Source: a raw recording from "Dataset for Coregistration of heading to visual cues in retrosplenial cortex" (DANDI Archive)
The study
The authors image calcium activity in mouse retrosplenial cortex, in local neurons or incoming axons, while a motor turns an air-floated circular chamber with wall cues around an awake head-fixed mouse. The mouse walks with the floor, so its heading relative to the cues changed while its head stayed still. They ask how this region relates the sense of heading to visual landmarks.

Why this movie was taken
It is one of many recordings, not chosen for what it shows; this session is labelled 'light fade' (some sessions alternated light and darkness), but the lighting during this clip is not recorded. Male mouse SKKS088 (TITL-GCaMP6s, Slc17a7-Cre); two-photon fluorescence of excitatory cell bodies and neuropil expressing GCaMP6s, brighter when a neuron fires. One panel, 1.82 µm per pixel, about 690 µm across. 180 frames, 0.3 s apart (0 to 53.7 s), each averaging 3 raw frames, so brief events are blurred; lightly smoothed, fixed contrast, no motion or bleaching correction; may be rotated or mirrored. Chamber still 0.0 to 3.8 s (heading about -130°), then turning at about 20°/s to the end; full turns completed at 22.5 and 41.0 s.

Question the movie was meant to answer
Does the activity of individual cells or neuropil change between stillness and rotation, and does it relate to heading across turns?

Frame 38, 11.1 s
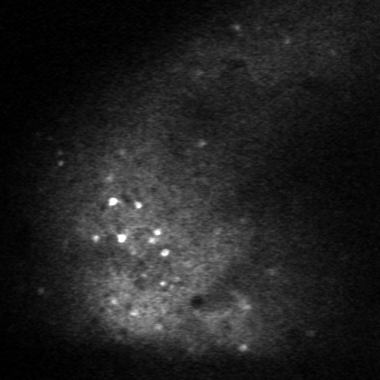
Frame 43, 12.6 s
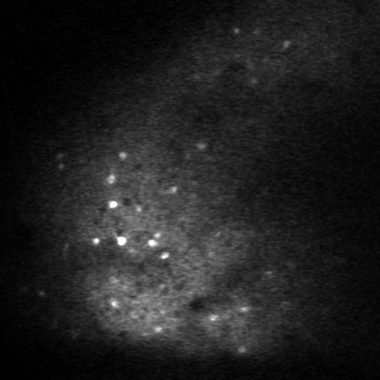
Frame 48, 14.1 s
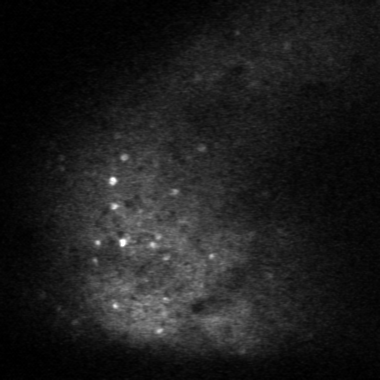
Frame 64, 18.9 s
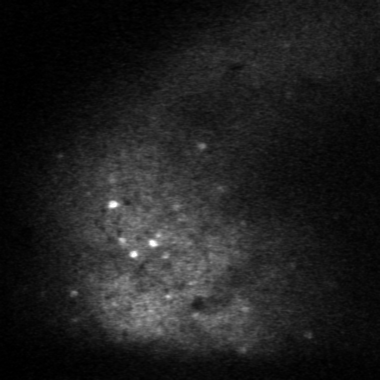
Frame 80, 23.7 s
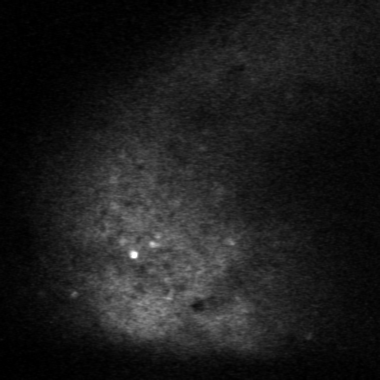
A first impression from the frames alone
A multi-cell set active near 11–14 s becomes active together again near 41–45 s, at a different heading. Seen: at about 10.5–14.1 s (roughly 130–200° into turn 1) the upper cell, left-margin cell, left cell and its touching body, a small lower-left cell and a lower-edge cell are bright or distinct, with some distant bodies. At 41.4–43.5 s (about 0–50° into turn 3) much of this list is distinct together again by position, while most are dim or absent between about 19 and 36 s. Inference: this could be an ensemble reinstated by an internal or behavioural state such as arousal or locomotion, and not by heading. The main rival is that tissue was similarly displaced in both epochs, so one focal plane may have been re-exposed. Movement and the ensemble could also share a cause, because a walking or struggling mouse both moves its brain and changes cortical state.

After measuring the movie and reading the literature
Repeated cell group not shown beyond chance
In one mouse's retrosplenial cortex 7 of 69 nerve cells were active at two separate times about 30 seconds apart, which is about what chance predicts (7.3), although a small repeating core of four or five cells cannot be excluded.

The first reader saw a set of cells active at 11-14 s and again at 41-45 s and suggested an ensemble reinstated by an internal state. Two tests this needs could not be run: comparison with running, pupil or face movement, and focus estimation from a z-stack. The cause is therefore untested.

What is seen: 4 of the 7 named cells recur and are mostly quiet between. The left cell is active at other times too, its touching body belongs mainly to the second epoch, and the lower-left cell is bright only in the first (125 against 18); the later spot is about 7 µm away.

The population as a whole does not clearly repeat. Of 69 strong cells, 24 were active in the first epoch and 21 in the second, sharing 7, where chance predicts 7.3. Across 24 choices of cells, threshold and window none reached p<0.05. The movie's best match between distant times is lower than shuffled traces usually give, while the same test detects recurrence in rec_16005542.

Evidence points the other way too. That best match is this very pair of epochs. New onsets overlap in 5 of 89 cells against 2.5-2.7 expected (p 0.07-0.08), the best pair of onset windows reaches p 0.085 after correcting for the search, and tight windows give up to 10 shared against 6.4 (p 0.059). The test needed 11 shared cells for significance, so a core of four or five cells could be missed.

Both epochs begin with displacement peaks, at 11.7 and 39.6 s. For one cell focus is an unlikely cause: the upper cell is dim at both peaks, brightens about 1 s later and decays over about 2.6 s with the tissue back. Others brighten during the displacement, displacement predicts about a third of the variance of three shared cells, and texture is slightly more alike between the epochs, so focus may contribute.

Heading is a poor explanation. The upper cell rises at 43° and -139°, views that symmetric walls could make alike, but it is silent at matching headings near 22 and 31 s.

Among 5 other movies only rec_16005542 shows recurring sets, in 4 of 6 event pairs, and 28 of its 200 cells are strongly predicted by displacement. Onsets followed displacement in 3 of 6 movies.

The source passages read do not discuss this; locomotion modulation here is known (PMC7438634). My conclusion, at about 0.6, is chance overlap of two busy epochs in this one short clip.

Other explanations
1. Small movement- or arousal-linked core of 4-5 cells (about 0.22).
- For: onset counts and tight windows above (p 0.059-0.21); onsets follow displacement speed in this movie (r 0.36, none of 2,000 shifts as high).
- Against: full-epoch overlap at chance; onset-displacement coupling is significant in only 3 of 6 movies; no behaviour record.

2. Focal-plane re-exposure as the main cause (about 0.13); it may contribute to some cells.
- For: both epochs start at displacement peaks; cell-free texture at 12.4-14.4 s resembles 41-42 s (0.719) more than 19-36 s (0.687); displacement fits R2 0.34, 0.36 and 0.32 for (112,179), (97,241) and (157,235) (each p 0.03), median over 89 cells 0.22 against 0.15 (p 0.03), 8 of 89 above 0.4 against 3.2 expected.
- Against: 1 cell clearly dissociates. The upper cell reads 13-17 at 11.1-11.7 s and 2 at 39.6 s, the peaks, yet 154 at 13.5 s and 138 at 14.1 s with dy -0.8 and -1.3; it decays with a time constant near 2.6 s, as calcium would. The other shared cells do not dissociate so clearly: (97,241), (121,242) and (123,155) brighten during displacement.

3. Heading or landmark tuning (about 0.05).
- For: the upper cell rises at 43° and -139°, nearly opposite, which symmetric walls could make alike.
- Against: upper and left-margin cells average at most 9 near 22-24 s and 31 s, at matching headings. Wall layout and lighting unknown.

4. Saturation or repeated frames: none repeated, 0.02% of pixels saturated.

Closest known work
Nearest: PMC7438634 (opened, passages). Locomotion modulates retrosplenial neurons in darkness and light, more than in V1. Same region and method; it measured running and, in the passages read, makes no claim of a recurring set. What would be left as new is only a fixed small core recruited at movements whatever the heading, which is not established here.

PMC8376248 (opened, passages): ensembles in mouse visual cortex during spontaneous and evoked activity, stable over days. Different area, formal ensemble detection.

PMC7318612 (opened, passages): axial motion during locomotion distorts synaptic calcium signals; it says cell bodies change relatively little for a few microns. Same confound, different structures.

PMC5557927 (abstract only): retrosplenial sequences during movement resembling place cells.

PMC10082791 (opened, passages): source paper.

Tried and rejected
A check failed on a library argument; redone in a check. The independent circular-shift null (p 0.006) was not used as decisive because it ignores that both epochs are busy; nulls conditioned on those counts were used. A first texture test could leak cell brightness and was replaced by masked filtering. That texture test is a weak guide to focus: in rec_16005542 its two movement events were no more alike (0.368) than each was to other times (0.335, 0.376). Following the cells into rec_16005529 was abandoned because cells did not match. Double counting was checked: no close, highly correlated pairs among the 69 sites.

Excerpting and averaging: the clip is 540 of 10,050 raw frames, so only two epochs exist to compare and recurrence cannot be tested properly. Averaging 3 frames blurs onset order to about 0.3 s and could hide brief movement, but cannot create the cells' reappearance. A single plane can turn axial motion into apparent activity.

